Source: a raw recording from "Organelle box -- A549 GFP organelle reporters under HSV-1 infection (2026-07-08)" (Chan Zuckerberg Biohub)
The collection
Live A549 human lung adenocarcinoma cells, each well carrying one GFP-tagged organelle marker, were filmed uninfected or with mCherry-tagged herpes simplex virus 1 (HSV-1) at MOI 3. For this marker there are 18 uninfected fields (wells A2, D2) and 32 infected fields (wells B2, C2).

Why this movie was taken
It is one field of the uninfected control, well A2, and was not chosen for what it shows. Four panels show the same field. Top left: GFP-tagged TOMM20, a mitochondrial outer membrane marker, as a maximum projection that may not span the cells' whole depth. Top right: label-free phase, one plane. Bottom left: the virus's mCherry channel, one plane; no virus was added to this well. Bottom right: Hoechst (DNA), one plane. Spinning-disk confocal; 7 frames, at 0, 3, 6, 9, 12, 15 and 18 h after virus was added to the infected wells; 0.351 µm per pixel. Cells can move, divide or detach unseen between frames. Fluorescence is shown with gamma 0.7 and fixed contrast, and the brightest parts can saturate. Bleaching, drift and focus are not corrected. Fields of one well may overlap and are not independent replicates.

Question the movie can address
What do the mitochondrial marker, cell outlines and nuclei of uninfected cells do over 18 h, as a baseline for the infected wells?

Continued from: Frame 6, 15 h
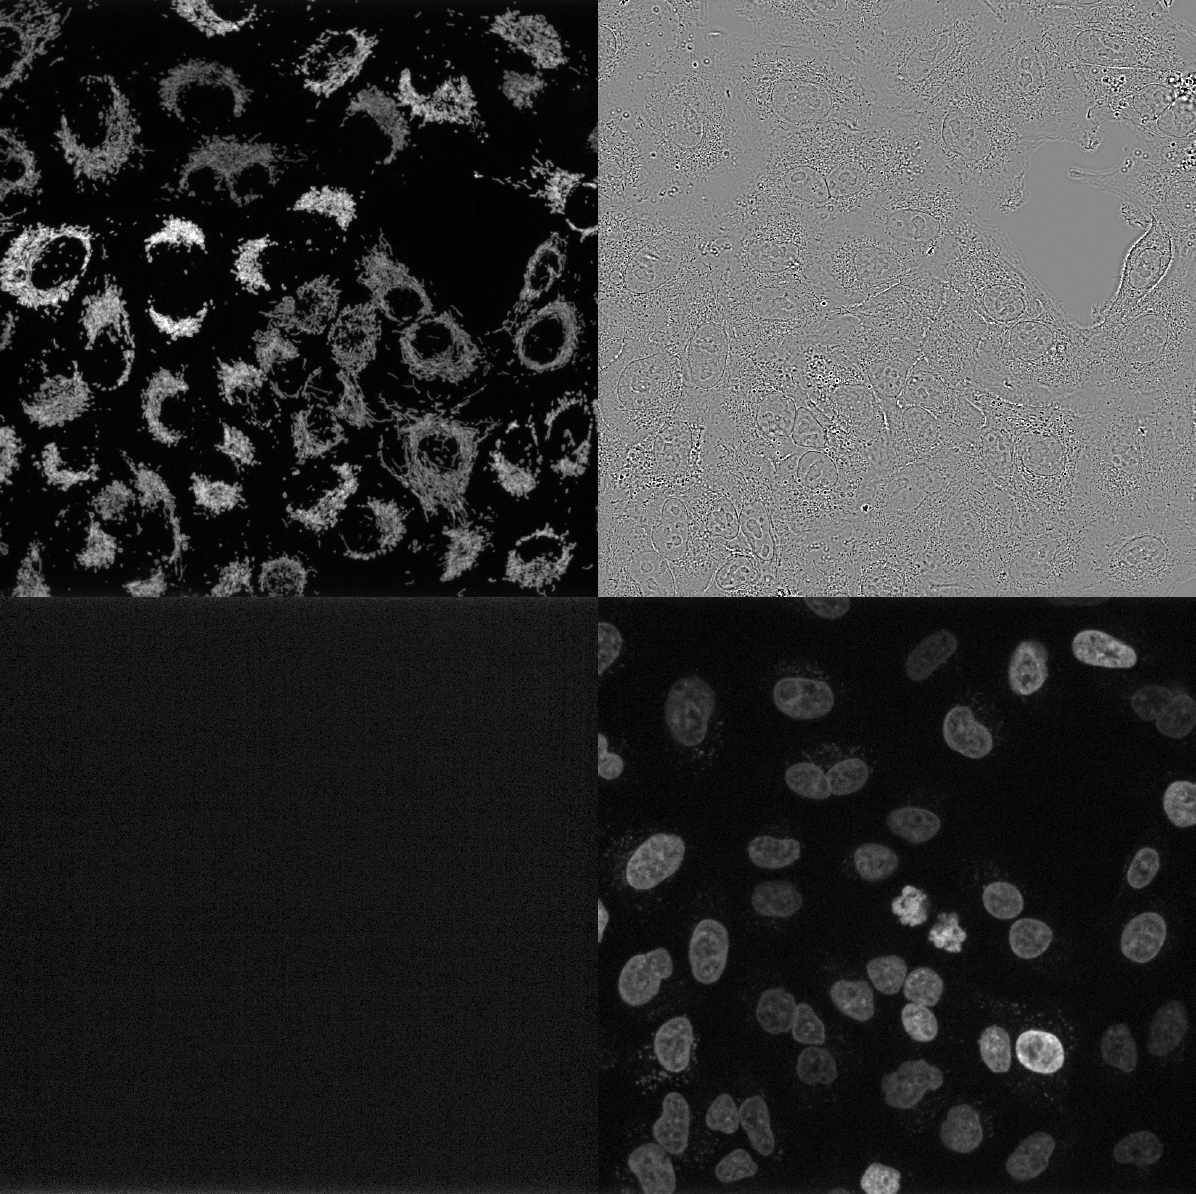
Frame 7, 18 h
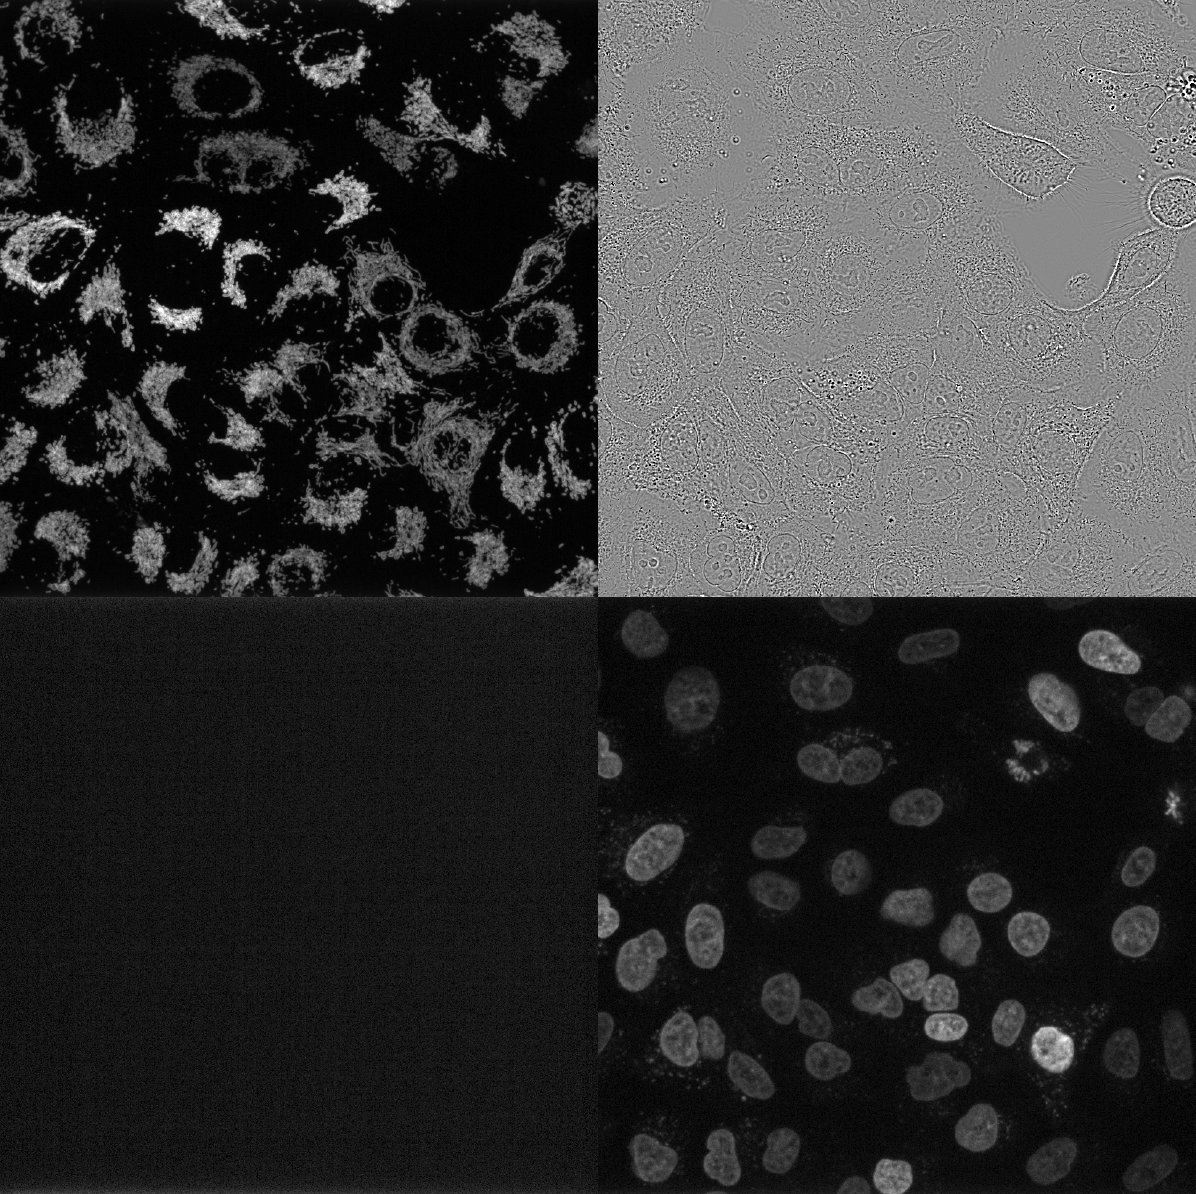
The culture is still dividing at the last time point, and two cells beside the gap are now in mitosis. The cell that was reaching in from the right at 15 h has withdrawn its protrusion and rounded up on radiating retraction fibres. Its chromosomes form a bar, probably a metaphase plate seen edge-on, and its mitochondria are short pieces filling the cell. At the gap's upper margin, a dim cell that had a smooth, indented nucleus now has chromosome clumps around a hollow centre. Its outline has contracted and its mitochondria are short and dispersed. Prometaphase is likelier than death, but no later frame can confirm it.

The upper central daughters' small, lobed nuclei have enlarged and smoothed, supporting recent mitotic exit at 15 h. One daughter's mitochondria have settled into a perinuclear arc, while the bright pair keeps its opposed crescents, so one-sided clustering can last into interphase.

mCherry stays absent. The uninfected baseline thus includes mitosis-associated fragmentation, perinuclear crescents and lobed nuclei.

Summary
TOMM20 follows mitochondria whose layout depends on cell shape and the cell cycle. Most interphase cells keep their mitochondria around the nucleus while cytoskeletal tracks, probably microtubules, spread some tubules outward. From 0 to 3 h, flattening cells opened bright mitochondrial clumps into separate tubules. The culture then proliferated: nuclei in the field rose from about 30 to about 50, though migration contributed and the open substrate shrank to a small gap.

At 9 h, a cell rounded into metaphase with short, scattered mitochondria; by 12 h, two spread cells with regathered mitochondria had replaced it. Another cell condensed its chromatin at 12 h while its tubules stayed long, and had two nuclei by 15 h. In that cell fragmentation came later than early condensation, compatible with CDK1-driven DRP1 activity described elsewhere (PMC10378656), although fragmentation in G2 is also reported (PMC3542011). Lobed post-mitotic nuclei at 15 h smoothed by 18 h, when two more cells were in mitosis.

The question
The movie partly answers the question. Uninfected cells stay spread, move, divide and fill space; most nuclei remain intact, while lobing can be transient after division (15, 18 h) or persistent. Mitochondria form rings, crescents or long networks in interphase and short, dispersed pieces in mitosis (9, 18 h). One-sided arrangements are common throughout: about two-thirds of nuclei lack mitochondria along more than a third of their margin at both 0 and 18 h, so crescents do not track crowding. One rounded, granular body at the right edge lost its TOMM20 signal between 0 and 9 h, probably a cell death in the baseline.

No cell-associated mCherry appears. In two infected fields it is faint or absent at 6 h and clear by 9 h, so its absence here is informative only from about then. Nuclei there fell (35 to 29 and 55 to 36) while they rose in two other uninfected fields (33 to 43 and 54 to 84). Infected wells thus need time- and density-matched comparison, with mitotic cells scored separately. Sampling every 3 h cannot give fission or fusion rates, and TOMM20 does not report mitochondrial function.

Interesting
The dim pair that replaced the micronucleated cell looked like two adjoining cells at 6 h, yet from 12 h their nuclei touch within one mitochondrial field, and the phase line between them at 15 and 18 h follows only the nuclear contact. Cytokinesis may have regressed, leaving a binucleate cell; close overlap remains possible, so confidence is low. A membrane marker and faster filming would decide.

The bright sister cells hold mitochondria on opposite outer sides at 15 and 18 h. The mirrored arrangement is clear in this pair; inherited centrosome position is a guess. Centrosome labelling, brief nocodazole treatment and scoring many sister pairs would test it.

Hoechst-positive puncta surround several nuclei from 0 h and rise from about 45 in the field to about 130–160 from 12 h, more than the nuclei did. They could be mitochondrial nucleoids, dye in lysosomes or cytoplasmic DNA. They overlap TOMM20 only modestly more than displaced positions do (59% against 52% at 18 h), so their identity is unknown, and Hoechst and TOMM20 differ in depth here. Matched z-stacks with anti-DNA and LAMP1 staining, plus a dye-free well stained after fixation, would separate these.

